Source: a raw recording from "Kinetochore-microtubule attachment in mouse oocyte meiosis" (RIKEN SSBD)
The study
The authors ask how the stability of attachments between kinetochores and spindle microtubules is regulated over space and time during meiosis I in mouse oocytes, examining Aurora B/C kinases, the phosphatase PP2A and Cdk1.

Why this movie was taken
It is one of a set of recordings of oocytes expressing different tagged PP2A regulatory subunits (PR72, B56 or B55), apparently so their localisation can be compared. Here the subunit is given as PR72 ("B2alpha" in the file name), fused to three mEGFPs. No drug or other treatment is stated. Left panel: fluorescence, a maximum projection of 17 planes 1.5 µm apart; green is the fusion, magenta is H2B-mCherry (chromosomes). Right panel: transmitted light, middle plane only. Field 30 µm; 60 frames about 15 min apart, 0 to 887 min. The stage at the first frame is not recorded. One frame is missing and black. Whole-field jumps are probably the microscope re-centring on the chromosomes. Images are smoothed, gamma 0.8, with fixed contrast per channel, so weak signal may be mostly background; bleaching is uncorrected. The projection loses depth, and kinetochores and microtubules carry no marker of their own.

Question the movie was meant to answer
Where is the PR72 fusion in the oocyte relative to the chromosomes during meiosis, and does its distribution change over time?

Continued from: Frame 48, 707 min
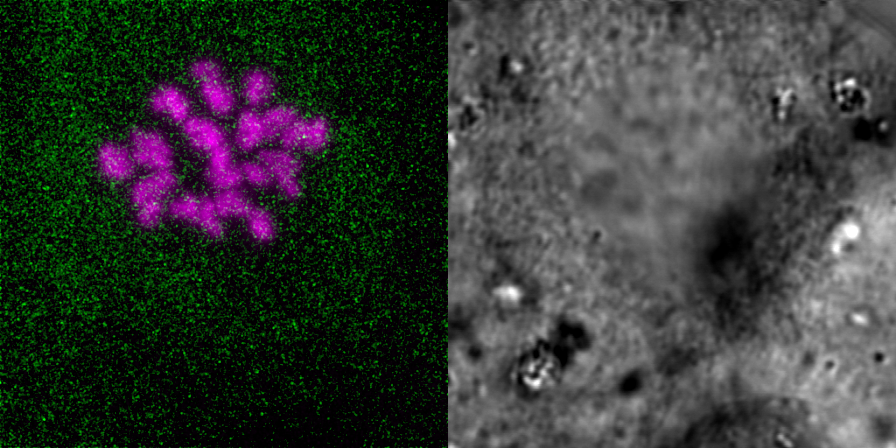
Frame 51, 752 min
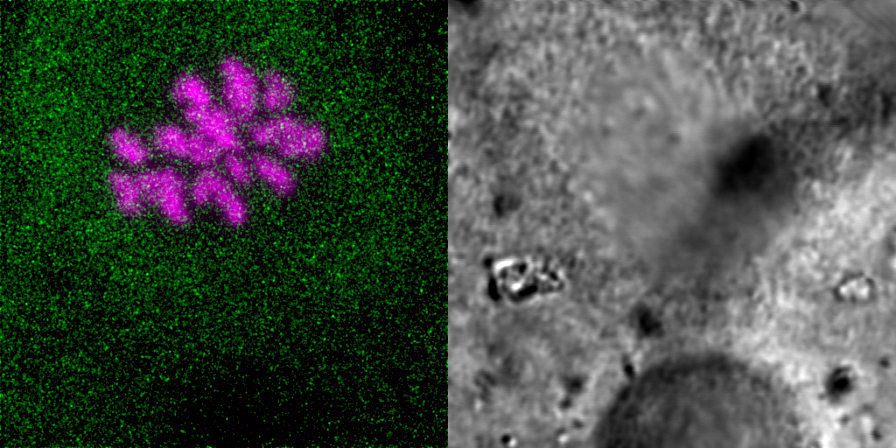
The egg is probably settling toward metaphase II: its dyads keep their loose, plate-like arrangement and are now only being adjusted locally. At 722 min, H2B-mCherry shows one small dyad standing 2–3 µm off the group, but by 737 min it has rejoined the edge, as expected if microtubules recapture and pull in strays. By 752 min the group is slightly tighter, about 15 by 11 µm. Several rods share a tilt, so the spindle may be seen obliquely rather than strictly end-on. About 16–18 bodies are resolvable, some overlapping, and no sisters have separated. Mouse eggs normally arrest here, with APC/C restrained by Emi2 until fertilisation, though arrest can't yet be shown.

The smooth zone beneath stays free of granules and clear fibres. The paler domain bordering the egg again holds faint, blurred H2B-mCherry signal at 737 min, which supports it as the polar body with most of its chromatin out of depth. The dark round body about 15 µm across is not a second candidate: it is probably the smooth sphere already beside the spindle in meiosis I, likely an oil droplet left by microinjection.

PR72-mEGFP is absent from that sphere and lower among the dyads than in cytoplasm on either flank, more strongly on one. Specks over dyads still form no paired dots.

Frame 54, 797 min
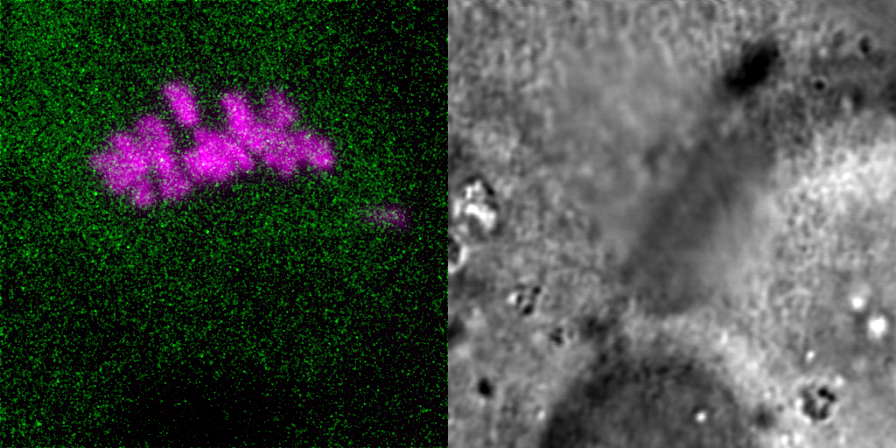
The egg's dyads now form a flatter band, as expected of a metaphase II plate coming into side view, although some real alignment probably contributes. H2B-mCherry shows the group about 15–16 µm long while its depth falls from 11 to about 8 µm. This happens gradually from 752 to 797 min, and several rods lie across the band with a shared tilt. Turning of the spindle would flatten the group without gathering it. Bodies along the lower edge were still offset at 782 min and have merged into the band by 797 min, whereas a rod on the other side still projects. No sisters have separated.

A piece of chromatin about 3 µm long enters view from 767 min, inside the rounded domain bordering the egg, and dims by 797 min. It strengthens the polar-body reading of that domain. It is too small for a whole set, but fainter, blurred chromatin lies nearby in the same domain, so the rest is probably outside the imaged depth.

PR72-mEGFP stays diffuse and faint, without dots on the aligning dyads.

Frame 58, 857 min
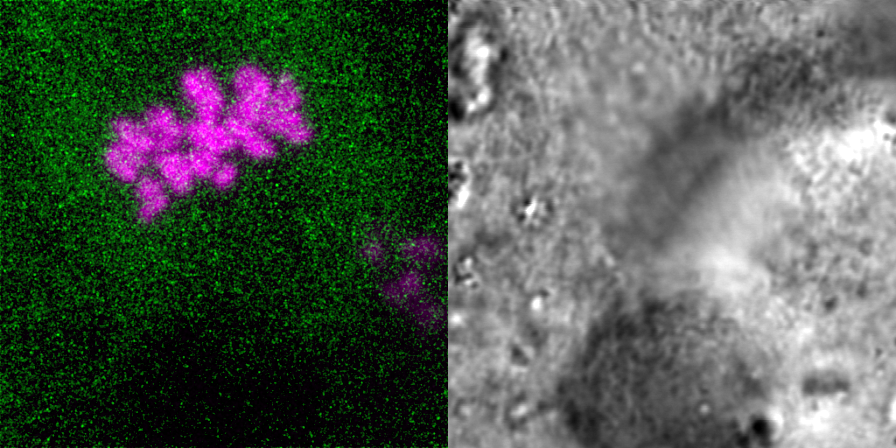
The egg stays in or near metaphase II, with its plate still imperfect and no sister chromatids separating. H2B-mCherry shows many rods sharing a tilt across the band at 812 min, which fits dyads lined up along one spindle axis. The rod that stood off the band at 797 min meets it by 842 min. A second rod stands apart at one end at 842 min and is no longer separate by 857 min, while others still project. Microtubules are probably still centring individual dyads, though the band also tilts by 15–20°, so spindle turning contributes.

The rounded domain beside the egg now shows at least four dim, separate chromatin bodies spread over about 6 µm. This makes the first polar body much more likely, and the small piece at 797 min was probably only part of its set.

PR72-mEGFP brightens in the cytoplasm at 857 min, probably from a change in depth, since it follows dimmer frames and coincides with that chromatin's return. It is higher on both flanks of the band than among the dyads, and no dots mark them.

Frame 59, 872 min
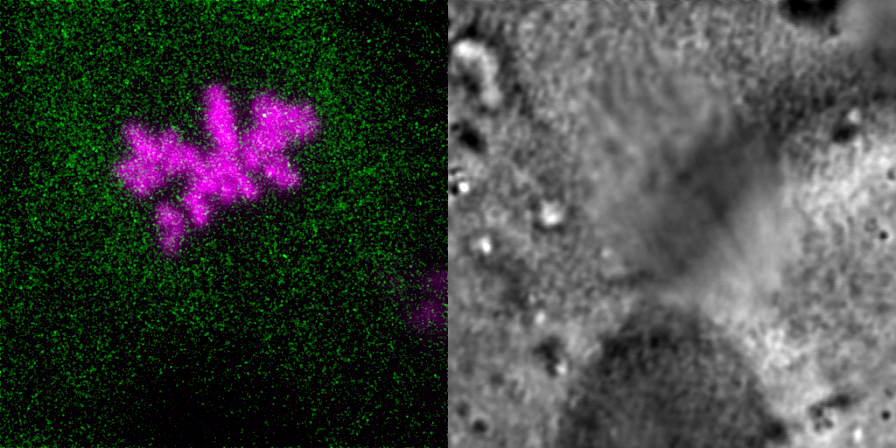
The egg remains near metaphase II with its dyads still unsettled, and no sister chromatids have separated. H2B-mCherry shows the band opening up: gaps widen between groups, rods project from both sides of a central chain, and its depth grows by about 1 µm while the length stays near 14 µm. A dyad that only protruded at one end at 857 min now stands clear. It lies on the opposite face of the band from the rod that stood apart at 842 min, so different dyads are taking turns leaving the plate. Microtubules are probably still shifting them, but a slight turn of the spindle could also expose these gaps.

Transmitted light now shows fine streaks beside the band in the granule-poor zone, roughly parallel to the longest rod, probably spindle fibres. The candidate polar-body chromatin is partly out of view.

PR72-mEGFP is lower between the dyads and along the spindle axis than in the cytoplasm on both flanks, consistent with partial spindle exclusion as in meiosis I. One bright speck over a dyad is isolated and unpaired, so it isn't evidence of kinetochore recruitment.

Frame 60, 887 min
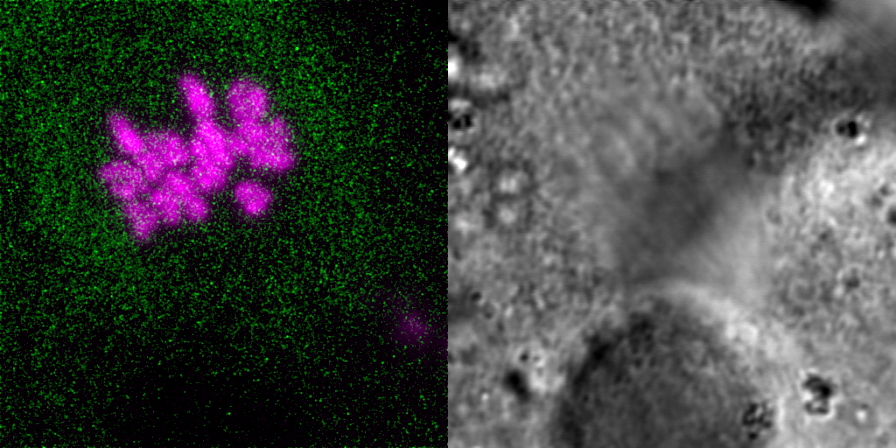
The recording ends with the egg still in meiosis II, probably held near metaphase: more than 6 h after anaphase I, no sister chromatids have separated. This fits the expected Emi2-dependent arrest, although no tight plate persists. H2B-mCherry shows dyads still changing neighbours: the dyad apart from the band at 872 min now appears to adjoin it, while a rounded dyad at the opposite end, previously touching the group, stands clear. The group is about 13 by 11 µm, and two rods on one side share a tilt. Unstable attachments or spindle turning could each explain these changes. Blurred streaks persist in the granule-poor zone, supporting spindle fibres there.

PR72-mEGFP remains diffuse, lower among the dyads than in cytoplasm on both flanks, and the bright speck at 872 min is gone, as expected of noise. Across the movie, PR72's clear change is entry into the nuclear space at envelope breakdown, followed by probable partial spindle exclusion. Visible chromosome or kinetochore enrichment never appears, though a weak pool can't be excluded.

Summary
The oocyte goes from prophase arrest to a second meiotic spindle without re-forming a nucleus. Its germinal vesicle broke down at 30–45 min, probably driven by Cdk1, and the chromatin condensed. Bivalents dispersed by 165 min and formed a ragged, broadly parallel band by 271 min, which fits opposing kinetochore pulls. They kept shifting until 481 min, probably as attachments were released and remade. In other work, Aurora B/C loosens attachments and PP2A-B56 stabilises them [PMC7072534]; neither activity is reported here. Homologues separated by 496 min, and one compact set lay in view by 511 min. This set stayed condensed and loosened by 601 min. Dyads then spread through prometaphase II and approached metaphase II from about 707 min. They still moved, but no sisters had separated by 887 min, consistent with arrest. Chromatin in a paler domain bordering the egg (616 min and from 737 min) probably marks the first polar body, though its extrusion was not seen.

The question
The movie answers this largely. PR72 is diffuse and cytoplasmic, mostly kept out of the nucleus at 0–30 min, and it enters that space by 45 min. As the bipolar spindle forms it becomes depleted there: from 316 to 451 min it is a quarter to a third lower over the chromosomes, and from 376 min also along the spindle beyond them, than in cytoplasm on both flanks. It is low around the chromosomes again at 481–496 and 571–601 min, and by 857–887 min the two-flank pattern returns in meiosis II. This suggests partial spindle exclusion. A sibling PR72 oocyte shows the same pattern. No coating or paired dots appear during alignment, around anaphase I or in meiosis II. In two companion recordings of the B56 subunit, made the same way, chromosome-associated dots are plain, so strong recruitment of PR72 would have been seen. A weak kinetochore pool is not ruled out, given noise, projection, bleaching and the lack of a kinetochore marker.

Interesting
1. Anaphase I began by 496 min although one bivalent was unaligned from 451 to 481 min. The checkpoint may tolerate a single misplaced bivalent, as known in mouse oocytes [PMC3898714]. I am moderately sure it was unaligned just before onset, but its fate is unknown. Test: track kinetochores with Mad2 and count the egg's chromosomes.

2. Dyads kept changing places until 887 min, and the flatter band of 797–842 min opened again. Attachments may stay unstable, or the injected droplet or imaging stress may disturb them; a sibling PR72 oocyte made a flatter meiosis II plate, so PR72 overexpression alone is a weaker explanation. The movement is fairly clear; the looseness may be viewing angle. Test: image tubulin and kinetochores in 3D, with mEGFP-only and uninjected controls.

3. PR72 is depleted in the granule-poor spindle zone, on the axis between two brighter flanks. Dense microtubules or membranes could restrict it, or the spindle may simply displace cytoplasm along the line of sight. A droplet, probably from injection, adds its own PR72-free patch and must not be read as spindle. I am fairly confident in the depletion but not its cause. Test: compare untargeted 3mEGFP in single planes, then depolymerise microtubules.

